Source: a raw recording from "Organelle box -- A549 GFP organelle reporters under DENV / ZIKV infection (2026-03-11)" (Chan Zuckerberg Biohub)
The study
Live A549 human lung adenocarcinoma cells, each well carrying one GFP-tagged organelle marker (MAP1LC3B, LAMP1, PNPLA2, RPL36, EDC4 or GOLGA2), were imaged in 3D every 6 h on a spinning-disk confocal in two uninfected wells, a dengue well and a Zika well.

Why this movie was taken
It is one of 9 LAMP1 fields from the dengue well (C2), part of a collection for following organelles during infection; it was not chosen for what it shows and may be uneventful. Left panel: GFP-LAMP1, a lysosome marker, as a maximum projection that may not span the cells' whole depth. Right panel: the same field in label-free phase, one plane, reconstructed from brightfield. There are 4 frames, at 0, 6, 12 and 18 h after the first; filming began a few hours after virus was added (exact delay and dose not given). Scale 0.353 µm per pixel. No channel reports which cells are infected. Cells can move, divide or detach unseen between frames. Fluorescence is shown with gamma 0.7 and fixed contrast, so the brightest parts can saturate; bleaching, drift and focus are uncorrected. Comparison movies show uninfected (A2, B2) and Zika (D2) wells; fields of one well are not independent replicates.

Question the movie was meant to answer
Do the distribution and brightness of the lysosome marker, and the shape and number of the cells, change over 18 h in a dengue-exposed well, and does any change differ from uninfected wells?

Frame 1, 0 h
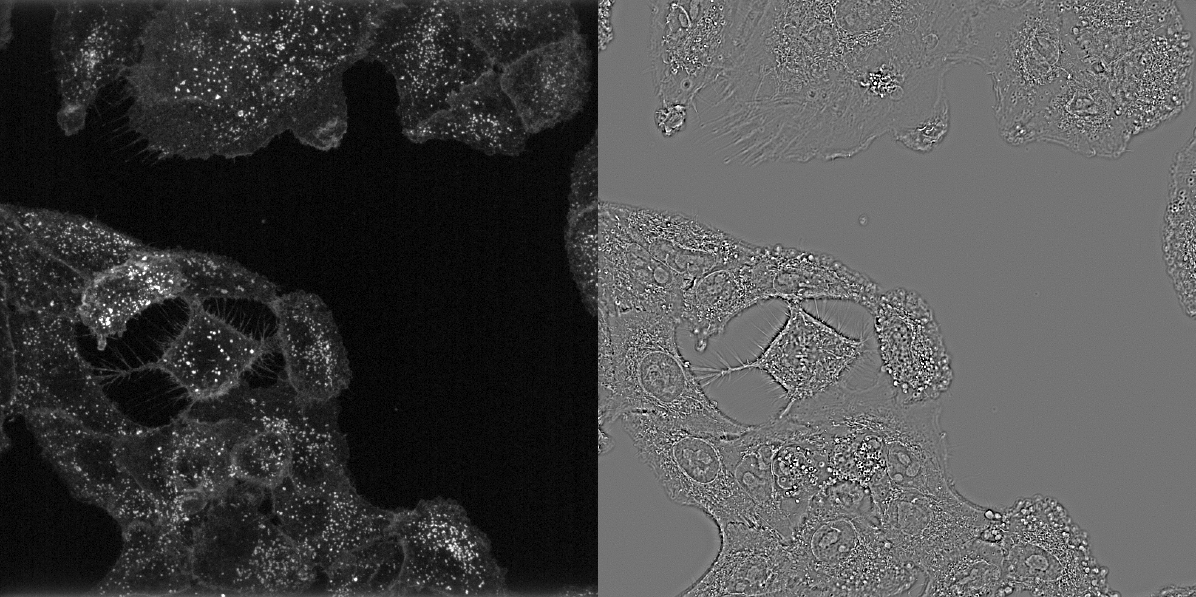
These A549 lung epithelial cells carry GFP-LAMP1, a glycoprotein of the late endosome and lysosome membrane. These acidic compartments digest endocytosed and autophagic cargo, and motors move them along microtubules between the nucleus and the periphery. From other work, dengue virus enters by endocytosis, fuses with acidified endosomes, then replicates on remodelled ER, with autophagy and lysosomes altered in many cell types. The experiment asks whether that cycle, over 18 h, shifts lysosome number, brightness or position, or costs cells.

A few hours after exposure, the cells look largely intact: they are spread in cohesive islands beside bare substrate, and phase shows nuclei with nucleoli and granular cytoplasm. Most lysosomes are discrete puncta dispersed through the cytoplasm, more clustered in some cells, and a few are large enough to resolve as rings, as expected for a membrane marker. LAMP1 also faintly outlines cell edges and thin fibres, so some of it is on the plasma membrane, perhaps because of tagging or overexpression. A diamond-shaped cell spans a gap, its concave sides suggesting tension between its anchored corners; its fine fibres could be filopodia or retraction fibres. One neighbour has much brighter lysosomes, but expression or thickness could explain that as readily as infection, which nothing here reports. This is an early reference, not a pre-infection baseline.

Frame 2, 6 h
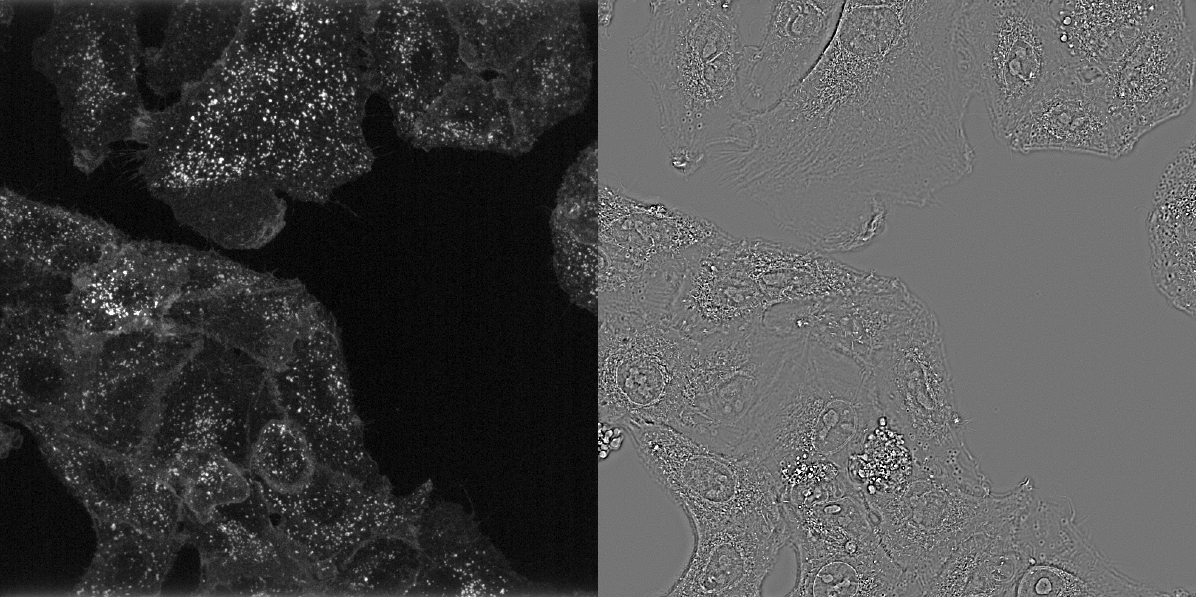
The cells are migrating and spreading, and the island has closed its internal gap: cytoplasm with dispersed lysosomes now fills the space around the former diamond-shaped cell, which can no longer be identified. Actin-driven protrusion and renewed cell contacts probably closed it, though the steps fell between frames. Cells now cover about 65% of the field, up from 54%, as expected from spreading or entry of cells.

Across the bare substrate, a broad ruffled lamella reaches toward the island. A smaller ruffled lobe already stood on that margin at 0 h, so this is probably continued protrusion. It is nearly free of lysosomes, which stop at a sharp boundary behind it, as expected if thin, actin-rich cytoplasm excludes organelles; it could also belong to an underlapping neighbour. In the large cell behind it, bright LAMP1 puncta have become nearly twice as dense, while elsewhere they became sparser. Lysosome expansion, reporter expression, or a change in focus or cell overlap could explain this local rise.

Within the island, a compact, rounded cell is full of coarse granules. A similar LAMP1-outlined granular cell lay in nearly the same place at 0 h, so this is probably a lasting state rather than new stress or death. Nothing here can be assigned to dengue.

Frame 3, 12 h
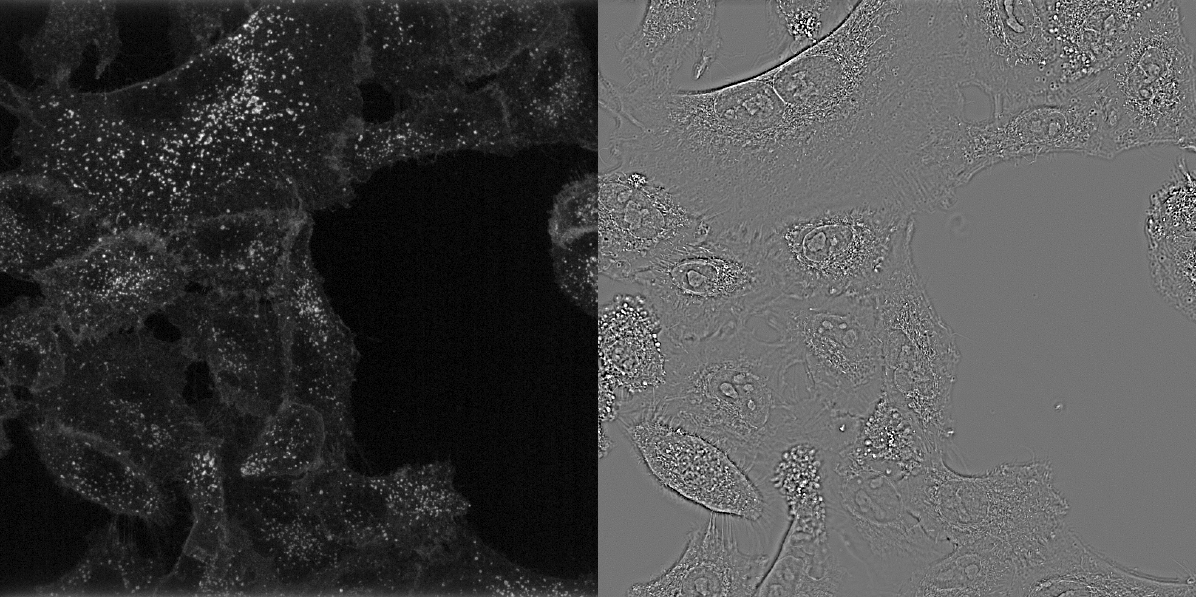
The two groups of cells have merged. The large lysosome-rich cell's cytoplasm now meets the cells it faced across bare substrate, and the ruffled lamella is gone. This fits protrusion giving way to cell contact, though island cells may also have moved up, and more of the large cell now lies inside the field. Its opposite margin is a smooth concave arc, probably actomyosin tension. Behind that arc two nuclei press against each other along a thin straight line, with no LAMP1-lined border between them such as other neighbours show, so one binucleate cell is likelier than two joined cells.

Its lysosomes now concentrate in a band beside the nuclei and thin out toward the new contact. Dynein-driven inward transport could do this, but so could reshaping around the nuclei.

Across the field, the brightest puncta are about a quarter dimmer than at 0 h, including in the formerly brightest island cell if it is the same one. Uninfected fields dim by 14–30% over the same time, so bleaching or falling reporter level fits better than a dengue effect.

Within the island, small gaps open and one cell narrows into a compact spindle, suggesting local retraction. A coarse-granular cell persists where the rounded one was, now more angular, and a second, column-shaped one holds dense LAMP1 puncta. No field-wide cell loss is evident.

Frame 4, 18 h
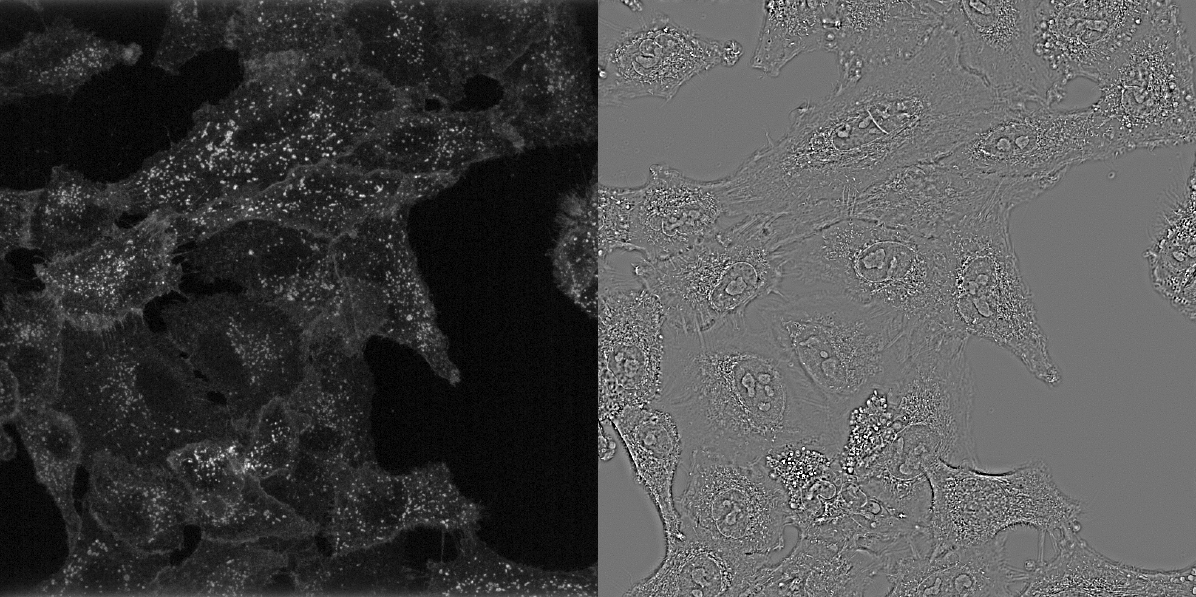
The cells keep remodelling their shape and contacts. The large lysosome-rich cell's concave margin is gone, its far side has withdrawn to leave bare substrate, and it is now one of two elongated, lysosome-rich bodies lying along a LAMP1-lined boundary. Two nuclei still appear pressed together along a thin line inside one of these bodies, so the binucleate cell has probably stayed whole; the other body is more likely a neighbour that moved in or was uncovered than a product of separation or division. Lysosomes spread along the long axes, so the juxtanuclear band at 12 h was transient and probably followed cell shape.

Gaps widen nearby, with fine fibres still bridging them, as expected when cells retract while adhesions hold. At the island edge, a cell extends a tapered process over bare substrate, and a notch opens beneath it.

The compact spindle is replaced by flatter cells, perhaps by respreading. Coarse-granular cells persist, and a bright LAMP1 cluster overlies one of them, suggesting lysosome accumulation or simply a thicker cell.

The brightest puncta are now about a third dimmer than at 0 h, while cell cover has risen from 54% to 71%. Uninfected fields also dim, by 23–46%, and also fill in, so a dengue effect is not evident.

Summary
LAMP1 lies in the membrane of lysosomes, which digest endocytic and autophagic cargo and move along microtubules, so their positions reflect both transport and cell shape. These A549 cells also crawl, adhere and pull on one another through actomyosin. At 0 h they formed separate islands with mostly dispersed lysosomes, and one diamond-shaped cell spanned a gap. By 6 h the island had closed that gap; across the bare substrate, a lysosome-poor lamella reached forward, and the large cell behind it showed more and brighter puncta. By 12 h the two groups had met, and that cell's lysosomes lay in a band beside two abutting nuclei, while small gaps opened within the island. By 18 h the nuclei still appeared paired, the band had given way to puncta spread along two elongated bodies, and gaps had widened beside them. Protrusion, contact and retraction probably drove this, but the intermediate steps fell between frames. LAMP1 puncta dimmed across the field, as they did in uninfected wells.

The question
The movie and its comparison fields answer this partly. Cell shapes and contacts changed clearly, and cell cover rose from 54% to 71%, with no field-wide cell loss evident; I did not count cells, and entry, exit, division or detachment could go unseen. The brightest puncta lost about 32% of their brightness over 18 h, although the large cell brightened at 6 h. Three fields from the two uninfected wells lost 23–46%, a second dengue field 42% and a Zika field 28%; cover rose in all of them. The dimming therefore shows no dengue-specific effect and could reflect bleaching, focus, thinner cells or falling reporter level. Lysosome redistribution was local and followed cell shape; I did not measure it against the controls. With one dengue well, few fields and no infection reporter, a small effect or one confined to infected cells remains possible.

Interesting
First, cells packed with coarse phase granules recur within the island at every time, and at 12 and 18 h bright LAMP1 puncta crowd the same cells. Granular cells also occur in uninfected wells, so they are not specific to infection. The granules could be lipid droplets or lysosome-related stores; in other work A549 cells had lipid droplets without multilamellar bodies at day 11 of culture and multilamellar bodies by day 21 [PMC5085087], and dengue promotes autophagic breakdown of lipid droplets [PMC6321027]. A neutral-lipid dye, LysoTracker and viral antigen staining would separate these.

Second, LAMP1 marks cell edges and fine fibres here and in uninfected wells. In HeLa cells much newly made LAMP1 passes through the plasma membrane before reaching lysosomes [PMC13193097], so a surface pool is expected, perhaps enlarged by overexpression. Surface antibody staining of unpermeabilised cells, including untagged ones, would test it.

Third, lysosomes stop sharply behind the 6 h lamella, and the large cell's later distribution tracks its shape. Actin-rich thin cytoplasm may exclude them, or the boundary may be an overlapping neighbour; my confidence is moderate to low. Imaging every few minutes with actin, microtubule and membrane markers, plus dynein inhibition, would distinguish these.

